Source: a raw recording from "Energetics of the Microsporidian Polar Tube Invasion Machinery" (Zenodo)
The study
The authors examine the energetics of the polar tube, the invasion apparatus of microsporidian spores. In this part, live Anncaliia algerae spores are filmed in a polar tube firing (germination) assay in media thickened with 0, 0.5, 1, 2, 3 or 4% methylcellulose, which raises viscosity; 0% is the control.

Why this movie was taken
It is one recording of many, collected so that individual spores can be compared across viscosities. This is spore 3 of the 4% condition, the most viscous. It has one greyscale transmitted-light channel (exact contrast method uncertain) and no fluorescent marker; brightness reflects refraction and focus, not a label. There are 196 frames, 7.59 ms apart (about 132 per second), from 0 to 1.48 s; the field is 41.9 by 41.6 µm at 0.1524 µm per pixel, with no printed clock or scale bar. Time 0 is only the clip start; the trigger, its timing and the temperature are unknown. The authors cropped the clip in space and time around one spore, which is not marked; other spores and their tubes may be in view. Light smoothing and a fixed nonlinear contrast curve boost faint detail. Anything out of focus or outside the crop may be missed.

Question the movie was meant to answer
How does polar tube firing proceed in medium of this viscosity, and how does it compare with the other methylcellulose concentrations?

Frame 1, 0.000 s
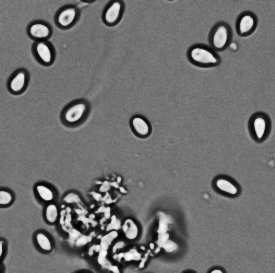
These are spores of *Anncaliia algerae*, a microsporidian parasite, each a dormant cell about 4 µm long inside a rigid coat of protein and chitin. From other work, the polar tube lies coiled inside, anchored at the apical end, with a posterior vacuole behind the infectious sporoplasm. On germination, pressure, probably osmotic, is thought to drive the tube out while it turns inside out, after which the sporoplasm passes through it into a host. Methylcellulose at 4% should increase drag on the emerging tube, so the experiment asks whether the spore's energy supply still suffices and which steps slow.

Most spores here are uniformly bright and refractile with no visible tube, consistent with intact, densely packed cells that have not fired. The enlarged spore differs: a dark spot interrupts its refractile contents, and a faint, blurred streak leads away from its narrower end. It has probably already begun to extrude a tube, much of it out of focus, although the streak could be a tube left from earlier firing. A second spore near the upper edge has a similar spot and a filament at one end, so it too may have germinated. A single frame cannot show whether either tube is still growing or whether cargo has moved.

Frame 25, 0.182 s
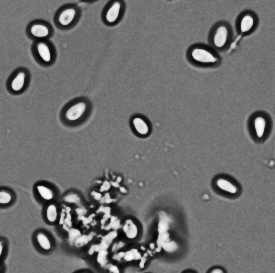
A spore in the upper-right cluster germinates in this interval. Its narrow end, closed at first, shows a small projection by about 0.09 s, which lengthens into a straight tube reaching about 3 µm by 0.18 s. The visible part therefore advances at only tens of µm per second, although a tip out of focus would be missed. Pressure inside the spore has probably ruptured the thin apical coat, and the tube is now everting, with new material turning outward at its tip. The spore body stays bright and refractile, so most of its contents, including the sporoplasm, have probably not left. The bright swelling on the tube coincides with a particle already there, so it should not be read as cargo.

The enlarged spore's streak does not extend, which favours a tube fired earlier over one still growing. Its dark spot fades as focus shifts, so that is not evidence of cargo movement. The pear-shaped spore at the far right has a newly irregular narrow tip, possibly an early opening.

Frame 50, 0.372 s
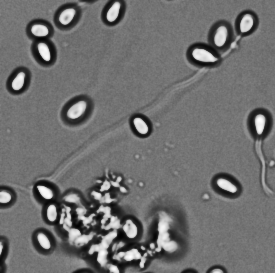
Two spores are now firing, at very different speeds. The upper-right spore's tube passes its pear-shaped neighbour, advances from roughly 12 to 36 µm between 0.243 and 0.311 s, and reaches the lower-left cluster. That is about 350 µm/s, close to the 300 µm/s reported as the upper speed for this species (PMC10468886), so the slow advance noted earlier was only the start; the opening coat or the first uncoiling perhaps resists most. The tube's wavy path stays nearly fixed as the front advances, as expected if the tube everts at its tip rather than sliding through this viscous medium. On meeting the lower-left spore the front slows about fivefold, to 60-70 µm/s, and follows the coat round until its tip shows on the far side by about 0.37 s. Growth has therefore not ended; contact with the spore, drag on a long tube or falling pressure could each explain the slowing.

The far-right spore's irregular tip was indeed an opening: its tube lengthens to about 9 µm, starting near 20 µm/s and then reaching 70-80 µm/s. Its body shifts about 0.5 µm backward, possibly recoil. Both bodies remain refractile, but a faint dark spot begins to form in the upper-right parent from about 0.3 s, while its tube is extending. Neither tube shows recognisable cargo.

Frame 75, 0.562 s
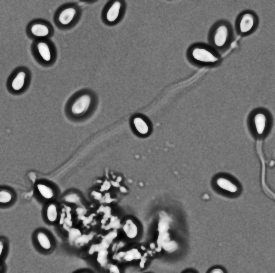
The upper-right spore's tube is still growing at its far end: having rounded the lower-left spore, its tip crosses the roughly 2.5 µm gap to the left-edge spore by about 0.41 s, at 60-70 µm/s. After 0.47 s this stretch drops and by about 0.54 s it has lost its connection in view, leaving rounded swellings at two bends. Tube still everting behind a hindered tip would buckle this way, but tube tilting along the optical axis would also look swollen, as would cargo, so sporoplasm exit is not shown. An obstacle need not be the cause, since two other spores filmed in this assay, one with and one without methylcellulose, kinked over their last few micrometres in open medium. The long tube behind stays in place. The parent's dark spot deepens until about 0.53 s while the spot in the upper-edge spore does not, so its contents are probably changing, perhaps because space opens where the tube lay coiled or because the posterior vacuole swells.

The far-right tube leaves the crop, so its final length is unknown; its body remains refractile.

The enlarged spore moves about 0.9 µm toward its streak between 0.43 and 0.50 s, more than half of it within about 25 ms, while its neighbours stay still. Its own tube may be tugging it, which would weaken the earlier view of a finished, inactive tube.

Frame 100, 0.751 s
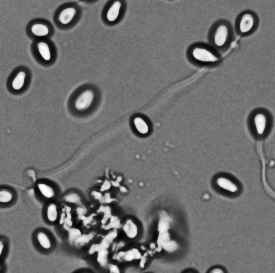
The fast phase of firing appears to be over in view, and the upper-right spore's tube is now slowly changing shape. Its proximal half holds its path, but its last few micrometres before the lower-left spore bow sideways by about 0.5-1 µm and meet the bend at a flatter angle, while the bend tightens into a hook. This is only a few µm/s, about a hundredfold slower than the advance. Elastic relaxation against viscous drag, or a little extra tube fed behind a hindered tip, could explain it. A faint strand lies between the left-edge spore and the bend, but it was already there before this tube arrived, so it is not evidence of renewed growth. The swelling below the hook shrinks without travelling onward, so it gives no support for cargo transport.

The parent spore's dark spot sharpens slightly while the body stays bright, suggesting internal rearrangement without obvious emptying. The far-right spore and its visible tube barely change.

The enlarged spore glides by a further 0.8-0.9 µm in the same direction, toward its own streak, while its neighbours stay still. A force from its out-of-focus tube would pull along just this line, although free drift of a spore at another height is still possible.

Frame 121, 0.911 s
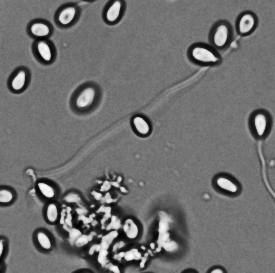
The upper-right spore's tube has nearly stopped moving, so the relaxation that followed firing is dying away. Its long shaft keeps the same wavy path, and only the stretch beside the lower-left spore settles slightly. The hook there draws into a compact knob, and a faint stretch below the lower bend now points down beside that spore, away from the left-edge spore that the tip had earlier reached. With so little movement behind it, this end is probably being reoriented or tilting through focus rather than lengthening, although extension beyond the visible part cannot be excluded.

The parent spore's dark spot becomes larger and darker, but the body keeps its size and refractility. The vacuole may be expanding, or space may be opening as the tube leaves. However, spots also sharpen in the upper-edge spore and a spore beside the debris while small particles fade, so a focus shift probably contributes. No cargo is seen travelling along the tube.

The enlarged spore keeps moving the same way, about 0.4 µm toward its streak, at roughly half its previous speed and more than its neighbours move. A slowing creep along one line fits a tube that shortens or relaxes elastically against the medium, though passive drift is not excluded. The far-right spore shows no clear further change.

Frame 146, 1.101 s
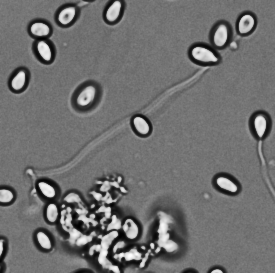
The upper-right spore's firing appears to have reached a mechanical standstill in view. Its long tube keeps the same path and the knob beside the lower-left spore stays put, with no advancing tip and no cargo recognisable along the shaft. A faint haze has appeared just beyond the knob, below that spore; it could be more tube lying out of focus, so the full length and true stopping time remain uncertain.

The dark spot in the enlarged spore returns and sharpens while its outline hardly changes, just as small particles in the medium fade. A slow focus change is therefore the likeliest cause, which also weakens the earlier idea that the parent spore's vacuole is enlarging, although its spot is somewhat clearer too. Both bodies stay refractile, so sporoplasm exit is still not shown.

The far-right spore shifts about 0.2 µm toward its tube, whose visible part becomes blurrier. Slow relaxation after recoil is possible, but so is drift or tilt.

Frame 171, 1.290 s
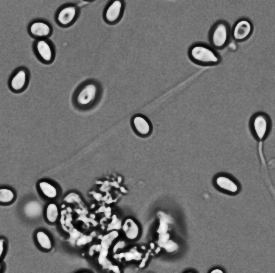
The upper-right spore has very probably delivered its sporoplasm. From about 1.10 s a smooth, rounded body swells and brightens just beyond the tube's far end, within about 60 ms, then holds steady at roughly 2-2.5 µm across, though defocus makes its size approximate. Over the same interval the parent spore's contents give way to a large dark centre inside a bright rim while the rigid coat keeps its outline, as expected if the sporoplasm has left.

The tube loses about half its contrast in a wave that starts near the parent at about 1.13 s and reaches the hook about 25 ms later, some 25 µm away, just as the round body stops brightening. Neighbouring spores stay sharp. The trailing end of the cargo passing along the tube, at roughly 1 mm/s, is the likeliest cause, and it leaves an emptied, thinner tube, although only about three frames record it.

The curves and hook straighten mostly after this wave. The parent moves about 1 µm toward the tube, fastest as the wave ends, and the lower-left spore shifts about 0.2 µm toward the parent while its neighbours stay put, as if the tube were shortening and pulling at both ends. Shortening after cargo emerges is known from other microsporidia (PMC10931468).

The earlier haze probably marked the hidden tube end from which the sporoplasm emerged. Delivery comes about 0.8 s after the fast advance; the far-right spore remains refractile, with no comparable emptying.

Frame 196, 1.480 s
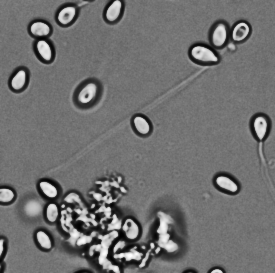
The upper-right spore has finished the visible part of its invasion sequence, and only slow mechanical settling remains. Its sporoplasm stays round and in place, without further swelling, while the emptied coat creeps about 0.3-0.4 µm toward the tube, at roughly 2 µm/s. A straight tube still shortening or relaxing elastically against the viscous medium could draw the light shell along, although drift is possible. The tube becomes slightly clearer only near the parent and stays faint toward the sporoplasm, well short of its contrast before delivery. A lasting loss of contents therefore explains its faintness better than focus alone.

The far-right spore now shows a small dark spot in its still refractile body. The parent spore showed one before emptying, so this may be an early rearrangement, but slight focus change is an equally good explanation. Its body has also crept back toward its tube, almost to its position before firing, so most of the earlier backward shift has been recovered.

At 4% methylcellulose, then, one spore probably completed firing and delivery in just over a second. Whether viscosity slowed either step requires the other concentrations.

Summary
A microsporidian spore stores a coiled tube inside a rigid coat. Germination everts the tube, probably under osmotic pressure, and the sporoplasm then passes through it. The upper-right spore showed much of this sequence. Its apex opened by about 0.09 s, and its tube crept out at tens of µm/s, then advanced from roughly 12 to 36 µm between 0.243 and 0.311 s. The wavy shaft held its place, as expected for eversion at the tip. The front slowed to 60-70 µm/s as it rounded the lower-left spore, reached the left-edge spore by about 0.41 s, and then buckled; the tube was nearly still by 0.9-1.1 s. Between 1.10 and 1.16 s a round body about 2-2.5 µm across, very probably the sporoplasm, swelled beyond the tube. The tube dimmed from the parent outward, the parent's contents gave way to a dark centre, and the tube then straightened. At 1.480 s the body remained in place and the coat was settling. The far-right spore fired more slowly, its tube left the crop, and its body never visibly emptied.

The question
The movie partly answers it. In 4% methylcellulose, firing starts slowly, reaches about 350 µm/s, slows fivefold after about 0.31 s, and is no longer visibly advancing after about 0.41 s with roughly 40 µm of tube visible. Probable sporoplasm delivery follows at 1.10-1.16 s, about 1.05 s after the apex opened (frames at 0.182, 0.372, 1.101 and 1.290 s). This is within the range reported for the species, up to 300 µm/s and 1.6 s for the whole process (PMC10468886), so high viscosity did not prevent firing or obviously slow the fastest phase in this spore. The far-right spore reached only 70-80 µm/s, so spores vary within one condition. Final tube length is uncertain because the far end was defocused and obstructed. Comparison with other concentrations cannot be made from this movie; it needs matched measurements of many spores.

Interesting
1. The tube was nearly still for some time before the sporoplasm appeared, and then lost contrast in a wave that ran about 25 µm in about 25 ms. A static phase before cargo emerges is known (PMC10381864). Here the trailing end of the cargo may have crossed the tube at roughly 1 mm/s, faster than the tube had extended. I am moderately confident, since only about three frames record the wave. Faster filming with labelled sporoplasm would test it.

2. The tube straightened after delivery, and its parent coat moved about 1 µm toward it while the spore at its hook shifted the other way. The tube probably shortens once cargo leaves, as in other microsporidia (PMC10931468). The enlarged spore made a similar sudden jump at 0.45-0.47 s and crept about 3.5 µm toward its own tube in all, so it may have been at the same stage; that is a guess. Three-dimensional tracking of tube length would test both.

3. The parent's dark spot appeared at about 0.3-0.5 s, during and just after tube extension, when a similar spot in a neighbour was unchanged. It might be space left by the tube or a swelling vacuole. Its later growth, at 0.75-1.1 s, matched a neighbour's spot and is probably focus. My confidence in the early change is moderate; a vacuole dye at fixed focus would test it.

